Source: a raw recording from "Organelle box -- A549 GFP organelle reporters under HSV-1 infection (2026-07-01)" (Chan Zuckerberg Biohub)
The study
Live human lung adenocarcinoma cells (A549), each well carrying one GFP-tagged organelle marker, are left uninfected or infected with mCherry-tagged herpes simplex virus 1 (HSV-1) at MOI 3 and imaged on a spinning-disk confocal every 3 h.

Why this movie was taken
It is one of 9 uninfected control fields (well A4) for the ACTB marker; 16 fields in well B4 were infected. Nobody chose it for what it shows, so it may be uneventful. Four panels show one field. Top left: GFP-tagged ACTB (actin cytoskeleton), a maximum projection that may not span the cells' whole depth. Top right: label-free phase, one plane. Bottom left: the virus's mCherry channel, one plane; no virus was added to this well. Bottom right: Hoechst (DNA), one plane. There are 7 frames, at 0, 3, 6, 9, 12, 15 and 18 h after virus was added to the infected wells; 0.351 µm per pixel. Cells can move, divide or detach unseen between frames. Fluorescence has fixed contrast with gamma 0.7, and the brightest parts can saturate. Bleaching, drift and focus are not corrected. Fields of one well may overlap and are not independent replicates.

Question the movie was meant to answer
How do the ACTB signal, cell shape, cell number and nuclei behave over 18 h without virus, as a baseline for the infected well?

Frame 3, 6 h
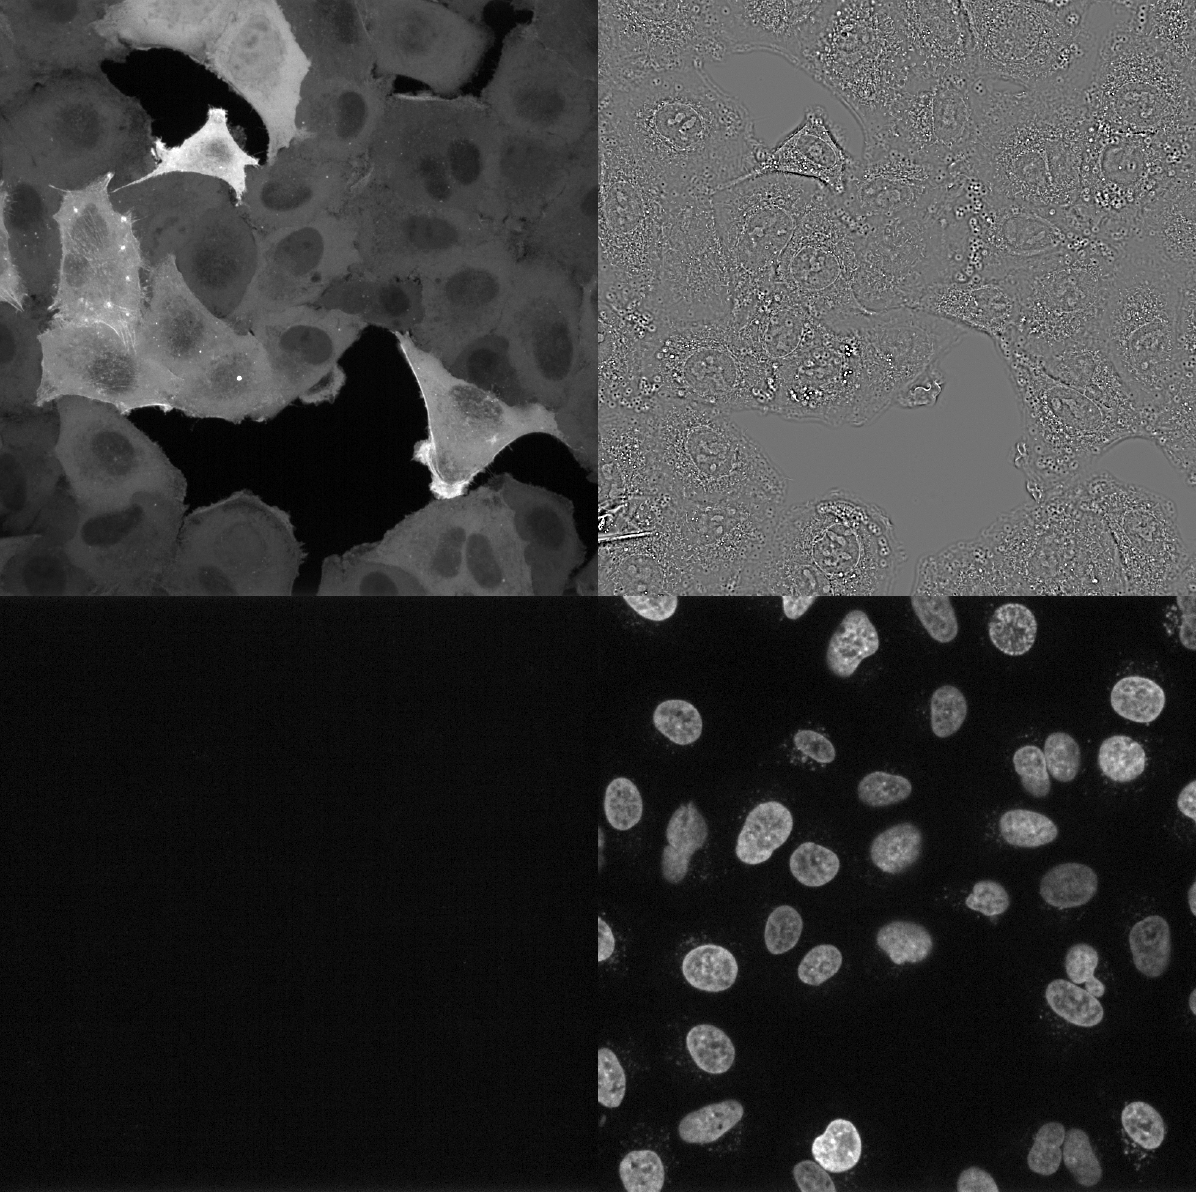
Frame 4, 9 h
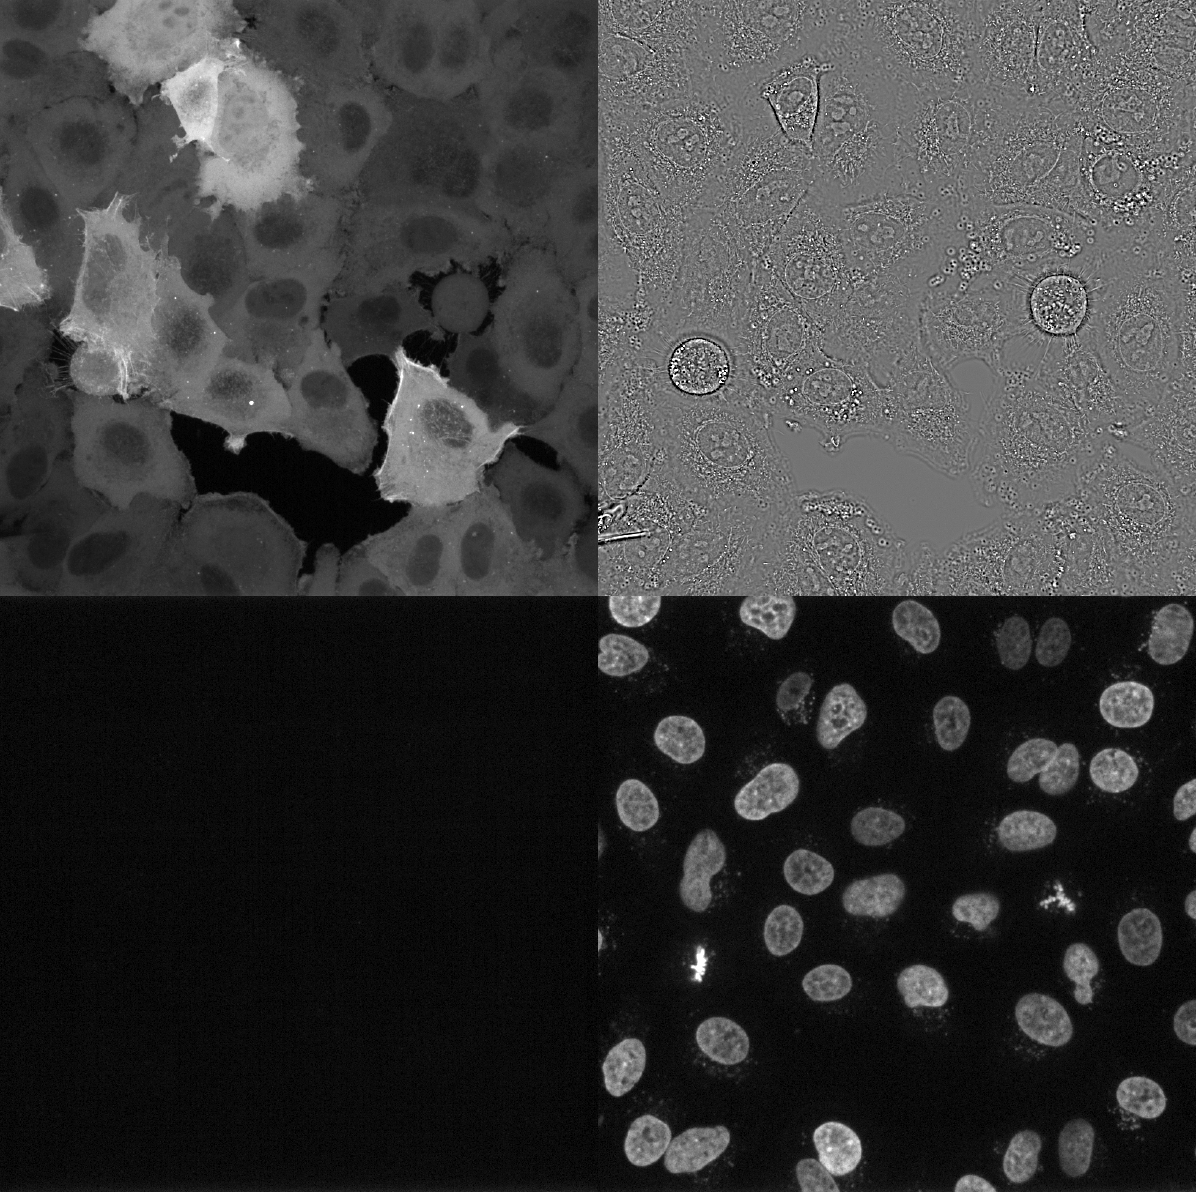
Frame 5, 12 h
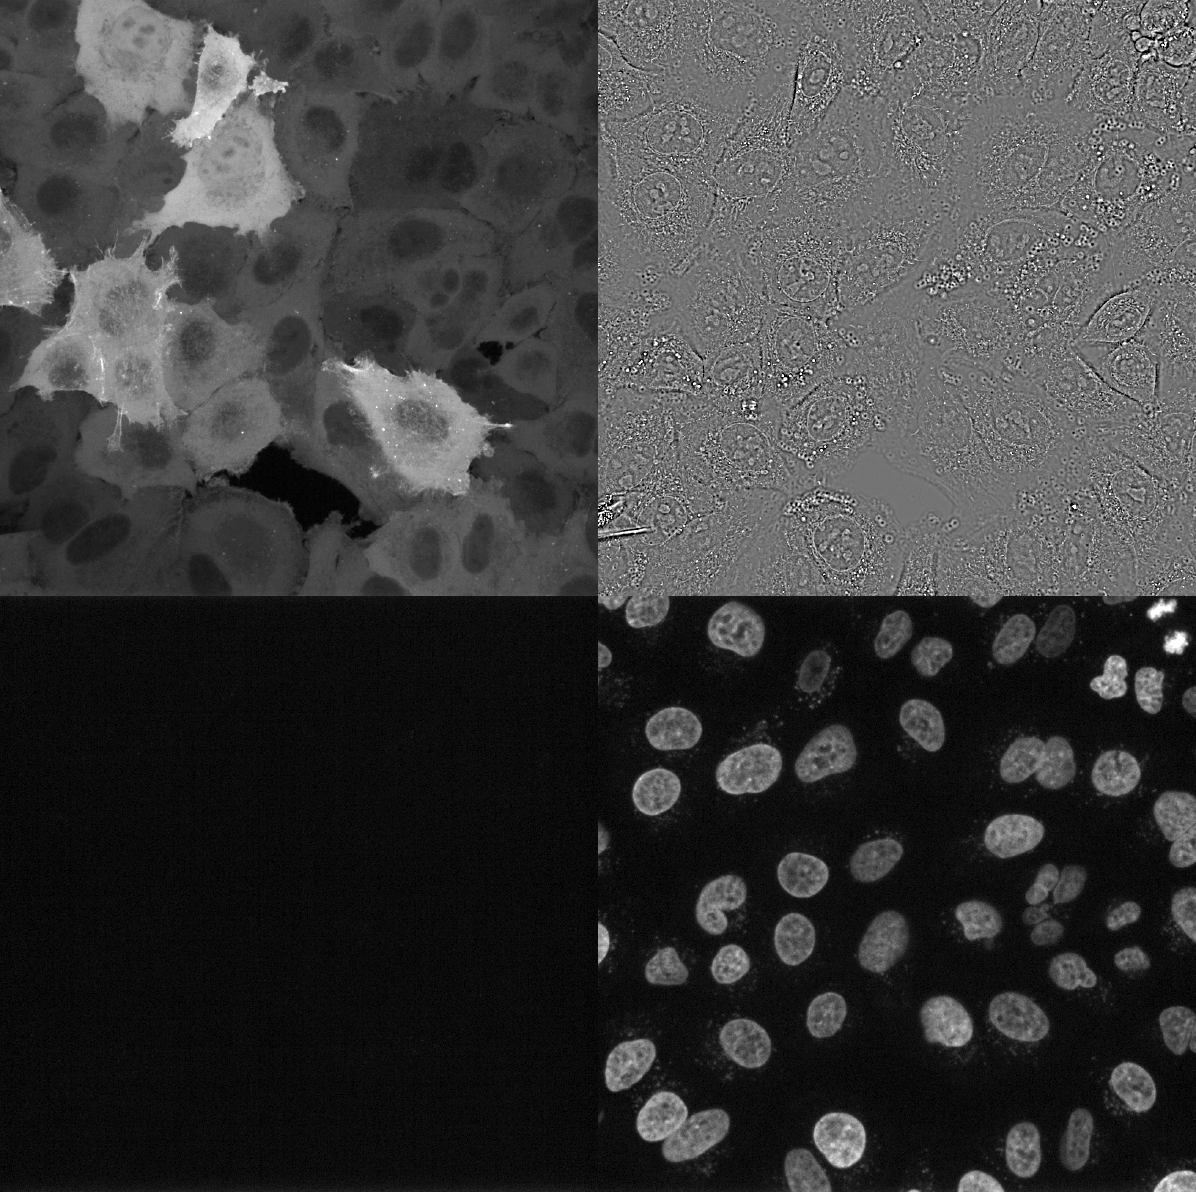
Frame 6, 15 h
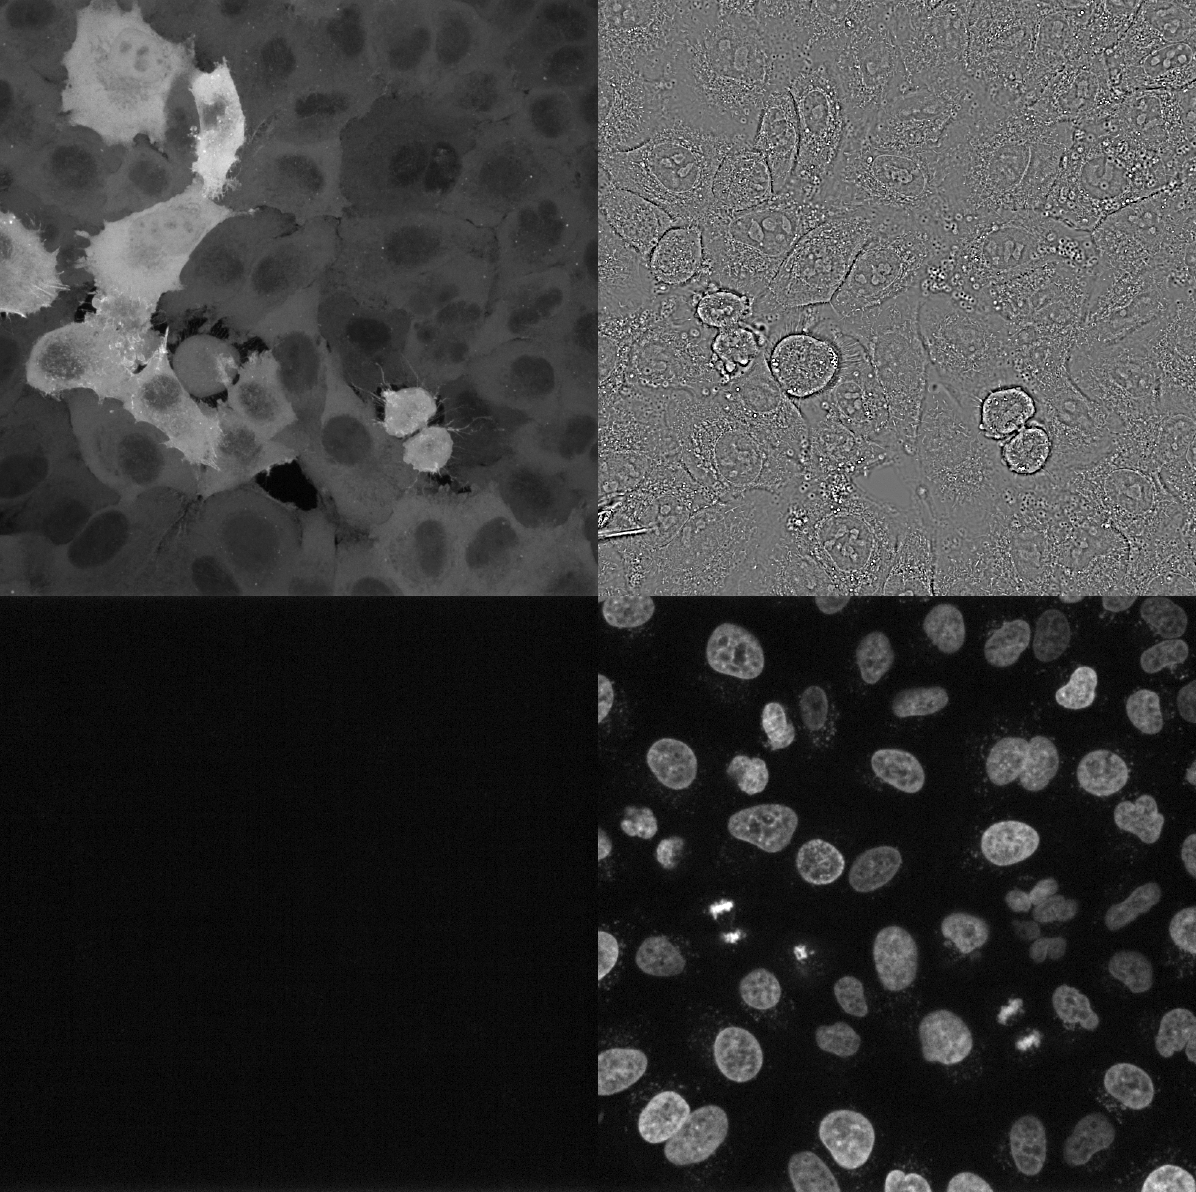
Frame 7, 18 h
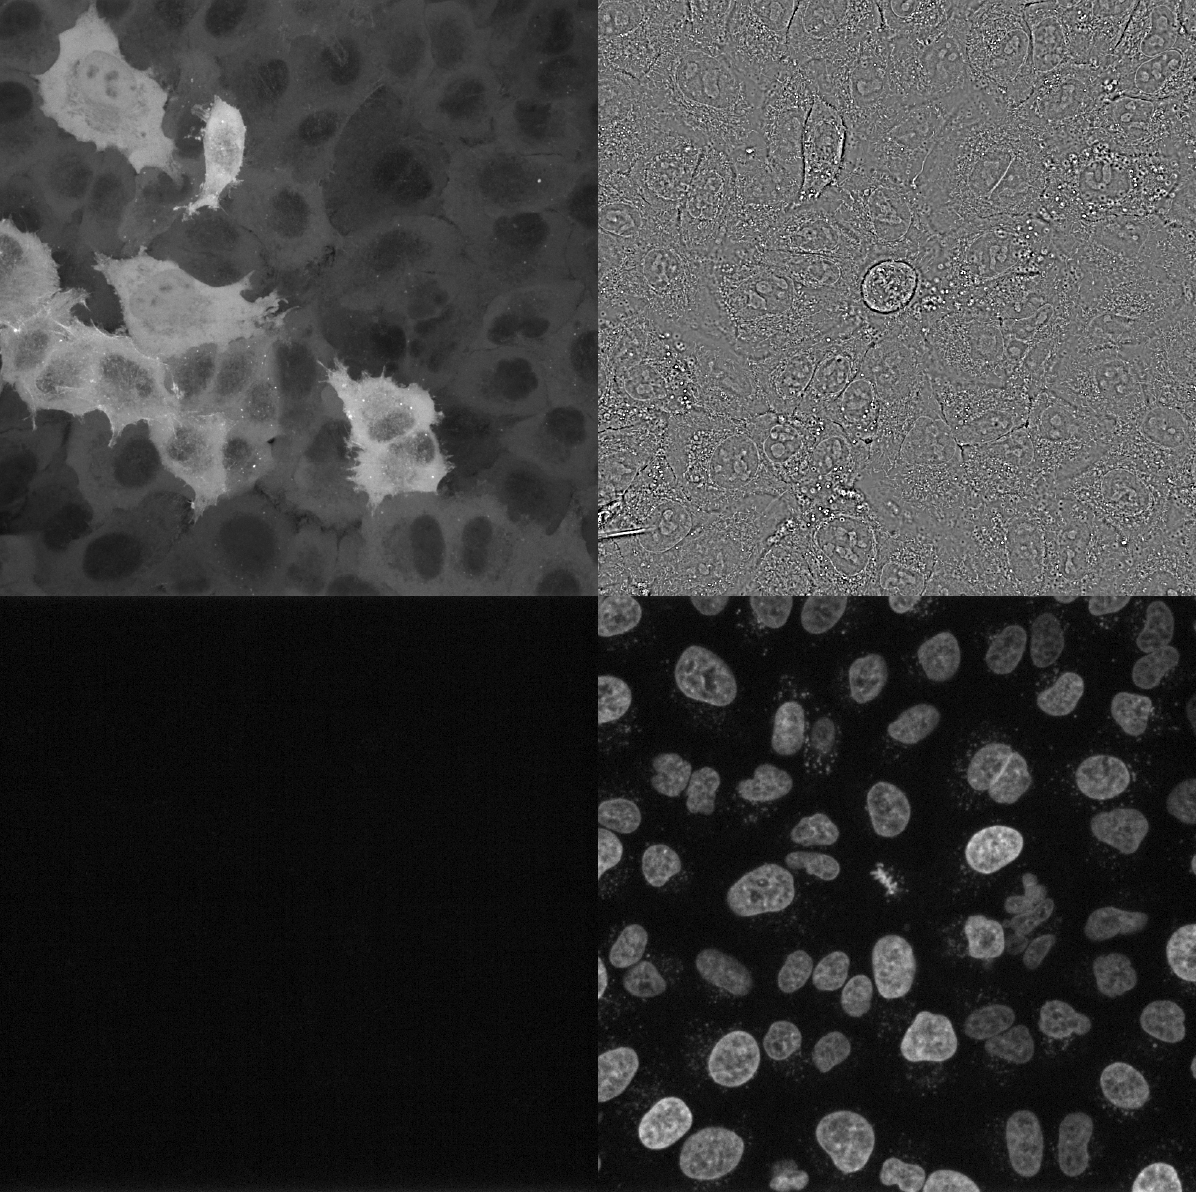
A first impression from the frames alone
Probable spontaneous tripolar mitosis ends as one flat cell with several unequal small nuclei and survives at least 6 h. Seen: a refractile sphere holds chromosomes in three arms with a few scattered pieces. At 12 h a flat, attached area at that place holds at least four small, dim, unequal nuclei with no clear border between them, and these persist and look more crumpled by 18 h. Established: multipolar spindles can lead to failed cytokinesis and polyploidy, and multi-micronucleated cells can also arise by mitotic slippage. Inference: this is one cell whose cytokinesis failed. It matters for the infected wells because multinucleation there could be mistaken for virus-driven fusion.

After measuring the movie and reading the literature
Three-armed cell division leaves a cluster of small nuclei
In an uninfected dish, one lung cancer cell with its chromosomes in three arms was followed three hours later by a cluster of four or five small uneven nuclei that lasted at least six hours, but whether they sit in one cell or two cannot be settled from this movie.

What cannot be shown comes first. No spindle pole, anaphase, furrow or membrane marker was recorded, division happened inside an unseen 3 h, and the border test that could be run did not separate one cell from two. This is 1 event, and 0 of 5 other movies opened repeat it.

The observation itself stands. One smooth nucleus of 298 µm2 at 6 h is replaced at 9 h by a rounded cell with retraction fibres and a Y-shaped chromosome figure, and at 12 h by a spread area 2.5 µm away with four segmented nuclear pieces of 75-136 µm2, one two-lobed. They persist, more folded, to 18 h. A neighbour's own division explains the adjacent pair of young nuclei. One measurement is awkward: Hoechst mass rises from 307 to 411 while the field fades. The rise is in area, which flatter nuclei in a single plane could give, but a contribution from another cell is not fully excluded.

The first reader saw no border and inferred one cell. With contrast raised, a thin GFP line parts the upper-left nuclei from the rest at 12, 15 and 18 h and runs on to a neighbour's border. At 12 h both interfaces along it are bright (1.07 and 1.06 of cytoplasm, 87th and 85th percentile of 171 control interfaces). But at 15 h it scores only 0.95, while an interface inside the supposed lower cell scores 1.05; at 18 h it could not be scored; and 10 of 104 interfaces that are mostly lobes of one nucleus also reach 1.05. The GFP panel is a maximum projection, nuclei exclude GFP, and a squeezed strip of cytoplasm could make such a line. The projection could thus create or hide a border, but not the Hoechst cluster, which is a single slice; nuclei outside that slice may be missed. I put two daughters by partial cleavage at 45%, one undivided cell at 33%, slippage at 14%.

For the infected well, one control point is useful: in B4_2 a multinucleate, micronucleated cell was there at 0 h, so multinucleation should not be scored as fusion without tracking. This is one cell, not a rate.

The dataset record reports nothing on this. The biology is known: HK2 lung cancer cells in tripolar mitosis give three daughters or, after fusion, two (PMC3071733), and spontaneous tripolar mitosis with high survival and cytokinesis failure occurs in MCF10A (PMC13325660). What remains is one untreated A549 example. The archive's 3D stacks could test the border.

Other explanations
1) One cell with total cytokinesis failure (the first reader's version), about 33%. For: tight cluster, no clear phase border, non-discriminating GFP measure at 15 h. Against: the line seen by eye and the two high interfaces at 12 h.
2) Mitotic slippage or exit without anaphase, about 14%. For: ragged figure, off-plate bodies, unequal nuclei. Against: three spatial groups. The unseen 3 h cannot exclude it.
3) Some nuclei come from another cell (overlap, mis-tracking), about 5%. For: the cluster's Hoechst mass is 1.34x the parent's despite fading. Against: 2.5 µm position match; only one nucleus there at 6 h; neighbours matched by eye.
4) Three complete daughters, about 3%. No second line at the right-versus-lower interface.
5) Virus or imaging artefact: negligible. mCherry panel maximum grey level 46 at 9 h; cluster present in both Hoechst and GFP, with nuclear outlines in phase, and changing shape over time.

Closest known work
PMC3071733 (opened, passages), nearest: HK2 lung cancer cells, live imaging of chrysotile-induced multipolar mitosis; tripolar metaphases gave three daughters, or two of the three fused during telophase/cytokinesis leaving two daughters. Same proposed outcome; differs in being induced, another line, tubulin imaged for 2-3 h, controls all bipolar.
PMC13325660 (opened in part): spontaneous tripolar mitosis in MCF10A at about 1-2%, 99.4% survival, cytokinesis failure giving polyploid cells. Same in being spontaneous and survivable; differs in line and numbers. Its supplementary Figure S8 is described as showing live imaging; not viewed.
PMC4891019 (opened in part): cytokinesis regression and multipolar mitosis after chrysotile in RPE-1 and LC-HK2.
PMC6721694 (opened in part): heat-induced multipolar divisions with cytokinesis failure and fusion.
PMC9957731, PMC2719800: only search openings read.
What is left as new: one untreated A549 example; no new mechanism.

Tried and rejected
My own border claim: in a first version I credited the 15 h value of 1.05 to the A-versus-rest line; its position (437,326) is inside the proposed lower cell and the A line scores 0.95, so the claim was narrowed. Automated cluster count: missed the target at 12 h and flagged crowded and infected nuclei; discarded. A4_0 as a second tripolar division (masses 282, 290, 259 from a parent of 887): a nearby nucleus (mass 360) is otherwise unaccounted for; not claimed. DNA mass as a ploidy test: single plane, and field median falls from 571 to 290 over the movie. Arm-angle match: no null test, hub estimate off-centre.

